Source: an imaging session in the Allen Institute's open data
# One picture, different cells: how small eye movements and pauses to drink reshape the visual cortex's response to new images

Two neurons in a mouse's primary visual cortex prefer the same photograph. The photograph flashes, and the first neuron answers. Then the eye jumps sideways by about a tenth of the pupil's width. On the next flash the first neuron is silent and the second takes over. Three flashes later the eye jumps back, and the two trade places again. Nothing on the screen has changed.

This happened during the mouse's first hour with eight new pictures, when one might expect growing familiarity to be the main force acting on the cells. Yet the average response of the picture-selective cells held steady while the mouse worked. Part of their variation from flash to flash followed the animal's own movements. Eye position helped decide which cells answered, and running or stopping helped set how strongly. Both could pass for something else: eye position imitated suppression by running, and stopping to drink exaggerated fast adaptation.

## The circuit and the task

Excitatory neurons in layer 2/3 of the primary visual cortex (V1) combine input from layer 4 with input from their neighbours and from other areas, and pass the result to higher visual cortex. Each is driven by particular patterns in a small part of the visual field, its receptive field. Local inhibitory cells regulate how strongly it responds.

This Allen Institute session followed 153 such cells, 175 µm deep in V1 of a seven-month-old female mouse. They carried the calcium indicator GCaMP6f and were imaged 31 times a second. Response sizes below are percentage rises in fluorescence. The surrounding mesh of axons and dendrites, the neuropil, also lights up with each flash. Its estimated contribution has been subtracted from the cells, which matters: with only a light correction, 150 of the 153 appear responsive.

The mouse was head-fixed on a running disc. A picture appeared for 250 ms every 750 ms and repeated until another replaced it. Licking after a change earned water. Occasionally a flash was left out. The mouse had learned the task with other pictures. Five minutes of grey screen came before and after the hour, and ten showings of a 30-second film ended the session.

For 42 minutes the mouse worked, catching 122 of 147 changes (83%) and licking on 5 of 22 sham changes, although it cut short 63% of trials by licking too early, which postponed the change. It typically ran, braked to a halt within about 0.35 s of a change, and licked at 0.46 s. Then, having earned about 0.9 ml, it quit, and caught only 3 of the remaining 94 changes. All measurements below come from this one animal.

## A quarter of the cells carry most of the picture code

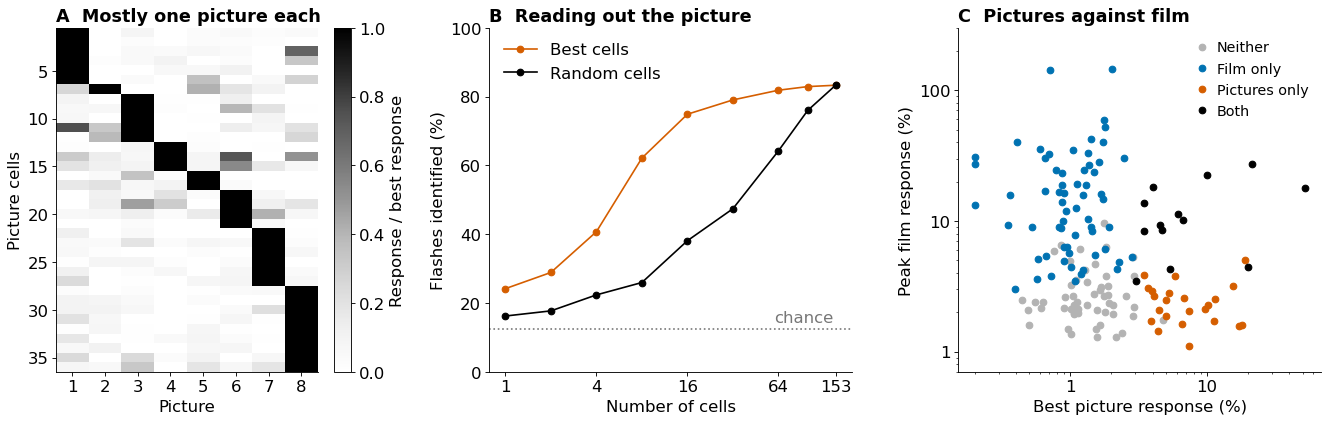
Thirty-six cells (24%) were selective among the pictures and averaged more than 3% to their best one. I call them picture cells. They were narrowly tuned although the pictures were new. In 32 of them no second picture reached half the best response, and the runner-up typically drew a fifth of it (panel A). The median best response was 6% and the largest 52%. Each picture was the favourite of between one and nine of these cells. Dozens more cells were selective but weak.

From a single flash, a linear readout of all 153 cells named the picture correctly 83% of the time on trials it had not seen, against 12% with shuffled labels. The best 8 cells gave 62% and the best 16 gave 75%. Cells drawn at random were much less efficient: 16 gave 38%, and it took about 100 to match the best 16 (panel B). The information arrived quickly. After a change, accuracy was at chance at 50 ms, 49% at about 110 ms and 77% at about 180 ms, well before the lick.

The strong cells had no monopoly. The other 117 together gave 53%, although the neuropil alone gave about 75%, so part of their information may be borrowed from their surroundings.

Other work has found that a few highly responsive V1 cells suffice to represent a natural image (Nature Communications, 2020, PMC7018721). The probable mechanism is a high firing threshold, held up by inhibition, which only a close match between picture and receptive field can cross.

## Many quiet cells were waiting for a different stimulus

The film drove 76 cells repeatably, and 63 of them were not picture cells (panel C above). These 63 had a median peak of 14% in the film. Their best picture drew about 1% on average, and a peak of about 3% when it replaced another. A film cell was typically near its peak for only about one second of the 30. The count is generous: 57 of the 76 still exceeded 3% when the peak was located on half of the showings and measured on the rest.

Responding to pictures gave a cell no advantage in the film. Thirteen cells answered both, where chance predicts 18, and the 20 strongest cells for each stimulus had just one member in common. This remained true when only the last quarter hour of pictures was counted, so a slow change in the recording is an unlikely cause.

That leaves 54 cells (35%) with no clear response to either. They were alive, but each produced a median of only about 24 large calcium transients in 75 minutes, against 126 for picture cells. Since the film woke about half of the cells that the pictures left quiet, my guess is that many of the remainder also have a trigger that was never shown.

## Eye position helps choose which cells answer

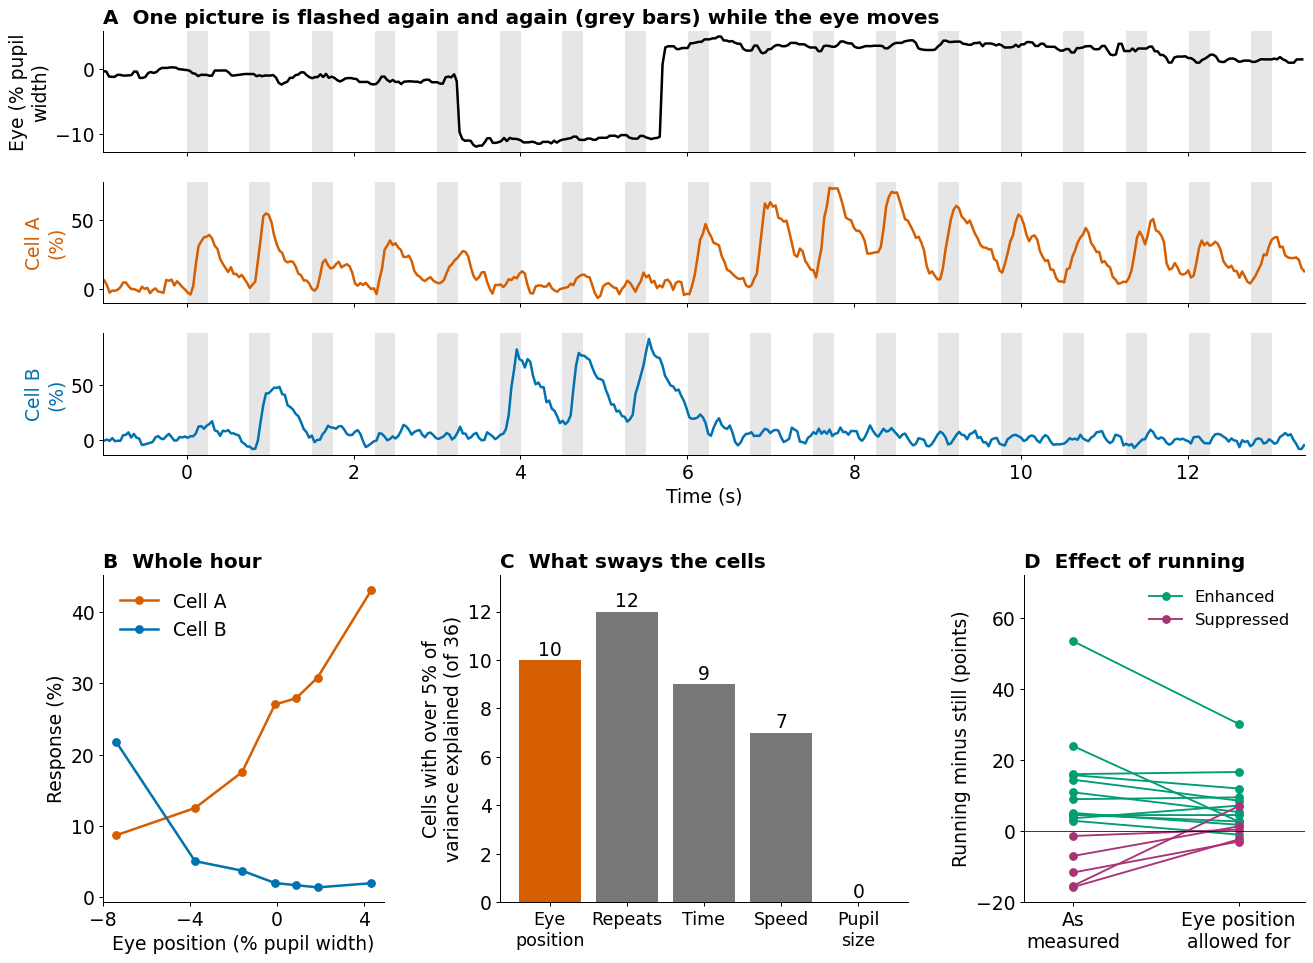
Panel A shows the exchange described at the start, a particularly clear instance. The first jump came as the mouse was finishing a drink, the second while it ran. The exchange reflected a rule that held over the whole hour (panel B). Between two eye positions about 12% of a pupil's width apart, cell A's response rose from 9% to 43% while cell B's fell from 22% to 2%. The eye measurements are not calibrated as angles, but such a shift is probably a few degrees.

Horizontal eye position predicted the responses of 14 of the 36 picture cells (39%) beyond what running speed, pupil size, repetition, elapsed time and brain motion could explain. In these cells it accounted for a further 11% of flash-to-flash variance on average, and up to about a third. It explained more than 5% of the variance in ten cells. Repetition of the picture did so in twelve, elapsed time in nine, speed in seven and pupil size in none (panel C). In the other 22 cells any effect of the eye was small.

Abrupt eye movements provide a sharper test, because they happen in the middle of a series of identical flashes. Across 96 such movements, the jump in a sensitive cell's response matched the jump predicted from its behaviour at other times, with a correlation of 0.67. The correlation was 0.65 when the mouse neither started nor stopped running. A general surge of arousal would not readily push two cells that prefer the same picture in opposite directions. The neuropil, which pools many cells, depended much more on speed than on eye position.

The simplest mechanism is optical. Turning the eye slides the picture across the retina, carrying an edge out of one receptive field and into another, and the firing threshold magnifies the difference. Receptive fields were not mapped here, so an internal signal of eye position cannot be excluded. Either way, part of what looks like unreliability in these cells is an orderly response to where the eye points. Most of it remains unexplained: all the measured influences together predicted only about a fifth of a picture cell's variance.

## Running enhances some cells and mostly only seems to suppress others

After quitting, the mouse alternated between long runs and rests, which allows the two states to be compared almost without rewards. Running raised the picture cells' mean response by a factor of 1.55, or 1.33 without the strongest cell. The effect was far from uniform. Twelve cells were enhanced, five were suppressed and nineteen showed no consistent effect. One cell went from 2% at rest to 19% during running; another fell from 21% to 6%. The picture could be read out on 87% of flashes during running and 68% at rest.

However, in this period the eye sat in a different place during running, displaced by about 8% of a pupil's width. Speed and eye position had a correlation of 0.67. Once eye position was allowed for, the average suppression in the five suppressed cells shrank from 10 percentage points to about zero (panel D above). It vanished or reversed in three and was much reduced in two. Their sensitivity to eye position earlier in the hour predicted 9 of those 10 points. Enhancement was sturdier, falling from 14 points to 8. With so few cells, and two such closely linked variables, these shares are approximate.

Running therefore seems to act by two routes. It can shift the eye, which helps some cells and hurts others, and it raises the gain of the visual response. It added no detectable drive by itself: on the final grey screen, firing inferred from the calcium signal during running was 1.01 times that at rest, though with a wide 95% interval (0.7 to 1.5). Published work finds that running boosts excitatory cells during visual stimulation but hardly at all in darkness; unlike here, it also boosted them on a grey screen (eLife, 2016, PMC5030095). Release from inhibition is one proposed source of this gain, though that study challenges the simplest version of the idea.

## The steep drop after a change goes with stopping to drink

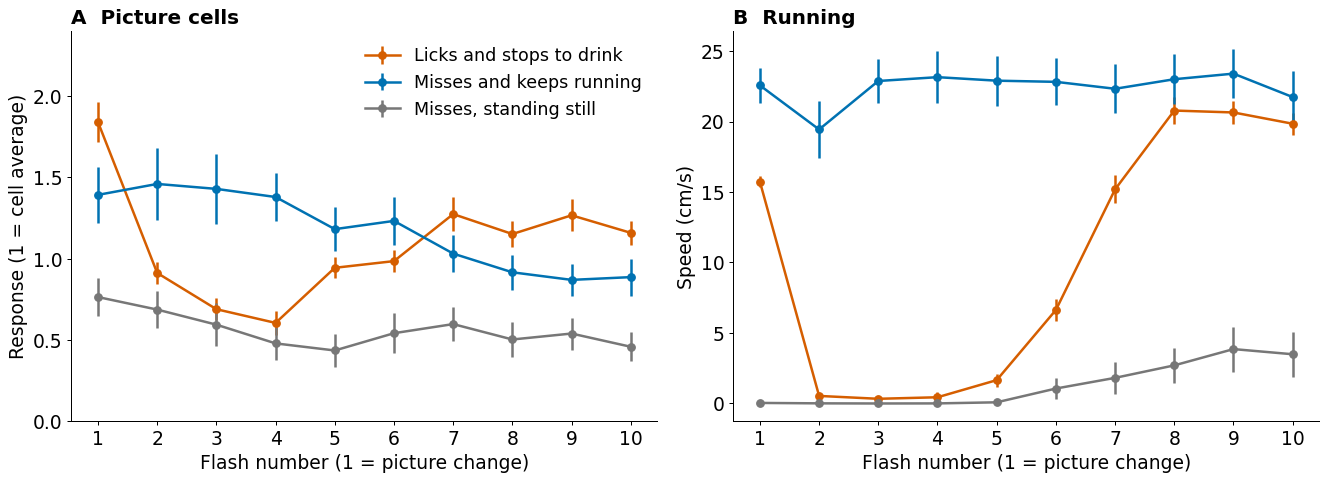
As expected in this task, a changed picture drew a larger response than a well-repeated one. With the mouse running into the flash, picture cells responded 1.6 times as strongly (95% interval 1.4 to 1.8), or about four times in inferred firing. Thirteen were individually enhanced.

What followed looked at first like nothing more than rapid adaptation. After the 126 changes at which the running mouse stopped and licked, responses on the third and fourth flashes fell to 35% of the first. But on flashes six to eight they climbed back to 62%, although the same picture was still repeating. This rebound appeared in 28 of the 36 cells and roughly coincided with the return to running. Simple fatigue cannot produce it.

After 45 changes that the mouse missed and ran straight through, there was no dip. The first response was weaker, but the third and fourth were 101% of it (interval 81 to 125%) and twice as large as during drinking. A gentle decline came later. Inferred firing shows fast adaptation in both cases but preserves the contrast: about 10% of the first response during drinking and 50 to 70% during continued running. Average eye position barely moved during drinking, so it is not the cause here.

Responses during drinking resembled those of the mouse standing still without water, so the stop itself may be enough. Licking and reward cannot be separated from it, however, and the missed changes came mostly later in the session. Recovery also began about one flash before the disc picked up speed, which hints at an internal state that precedes movement.

Adaptation also built up more slowly, over roughly 15 seconds. In the running mouse, responses fell to about three quarters of the change response on flashes 7 to 12 and to about 60% on flashes 21 to 40, or a quarter in inferred firing. They fell no further in the nine series that lasted longer than 30 seconds. Depression of recently used synapses is a plausible cause. The early plunge is probably adaptation combined with a temporary loss of running gain.

## The size of the change signal does not settle the decision

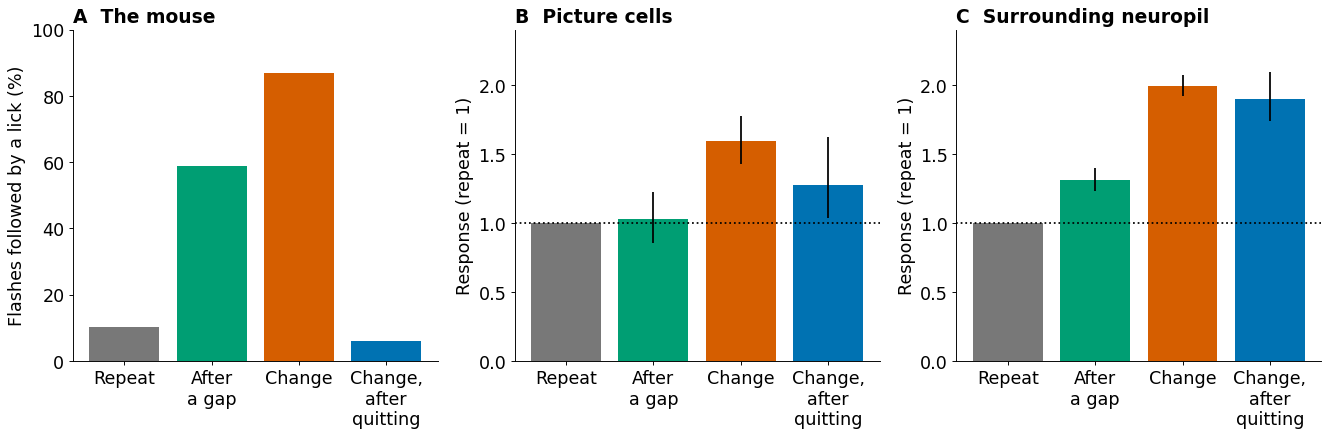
The figure compares four kinds of flash, all arriving while the mouse ran; error bars are 95% intervals. When a flash was left out, no cell showed a reliable rise during the gap, and the mouse almost never licked. But when the same picture returned, the mouse licked on 46 of 78 occasions (59%), against 10% for ordinary repeats. It did so with the same 0.46 s delay as for a real change.

Such errors are known, and a model in which depressed synapses recover during the gap reproduces them (PLoS Computational Biology, 2021, PMC8480767). This session gives that account partial support. After a gap the neuropil response was 1.3 times the usual size, against 2.0 for a real change. A readout trained to tell changes from repeats scored 0.87 on a scale where 0.5 is chance and 1 is perfect, and it also rated the returning picture as somewhat change-like, at 0.70.

Against the account, picture cells hardly recovered. Their response was 1.03 times the usual one (interval 0.9 to 1.2), or 1.4 times in inferred firing, far short of a real change. They responded no more strongly when the mouse was fooled than when it was not. The signal that misleads the animal may lie in other cells, or in a pattern that summed activity misses.

The opposite mismatch appeared after the mouse quit. Provided it was running, picture cells still answered a change at 80% of their earlier strength (interval 64 to 102%), and the whole population at 79%, or about 60% in inferred firing. Yet the mouse licked after only 2 of these 35 changes. It did not look drowsy: its pupil during running was 25% wider than before. It also still appeared to notice, because it at least halved its speed after 13 of 31 unanswered changes, against about a tenth of repeats.

Sensory strength was not irrelevant. While the mouse worked, the pictures that drove this patch best were caught most often (rank correlation 0.76 over eight pictures), and responses tended to be larger on hits than on misses. But my guess is that quitting reflects satiety acting on circuits beyond these cells, which went on reporting changes that the mouse no longer answered.

## Novelty left little mark on the average, though single cells changed

The first-ever flash of a picture was unremarkable to the picture cells. Their response was 1.01 times that to the picture's next five arrivals, although with only eight such flashes a difference of 20 to 30% could be missed. Across four successive stretches of the working period, their mean response was 1.07, 1.08, 1.13 and 1.16 times a fixed reference. The neuropil showed a little more. Its first-ever response was a third larger than the next five, though half of that excess came from the flash that ended five minutes of grey screen. Its change response slipped from 3.7% to about 3.0% after the first ten minutes.

Individual cells were less steady. Six of the 36 changed strength significantly within the first half hour, four upward and two downward. The eye also crept sideways over this period, and only about half of these changes survived allowance for eye position and arousal. Some changes did look real. At similar eye positions and speeds, one cell fell from 27% to 4% and another from 22% to 2% between the first quarter hour and minutes 22 to 42, while a third grew from 5% to 22%. A readout trained on the first quarter hour still identified 74% of flashes in minutes 30 to 42, compared with 87% for one trained across the hour.

Excitatory cells are known to be more selective for long-familiar pictures than for new ones (eLife, 2020, PMC7043888), and these changes could be the start of that reshaping. This is a guess. The tissue slid by about a seventh of the field's width during the session, mostly in the second half, and a small change of focus could also dim or brighten a cell's response. No familiar pictures were shown for comparison. Behavioural changes are known to contribute to apparent drift in visual cortex (eLife, 2022, PMC9481246), and in this mouse a slight turn of the eye could change a cell's response within one flash as much as anything seen over the hour.

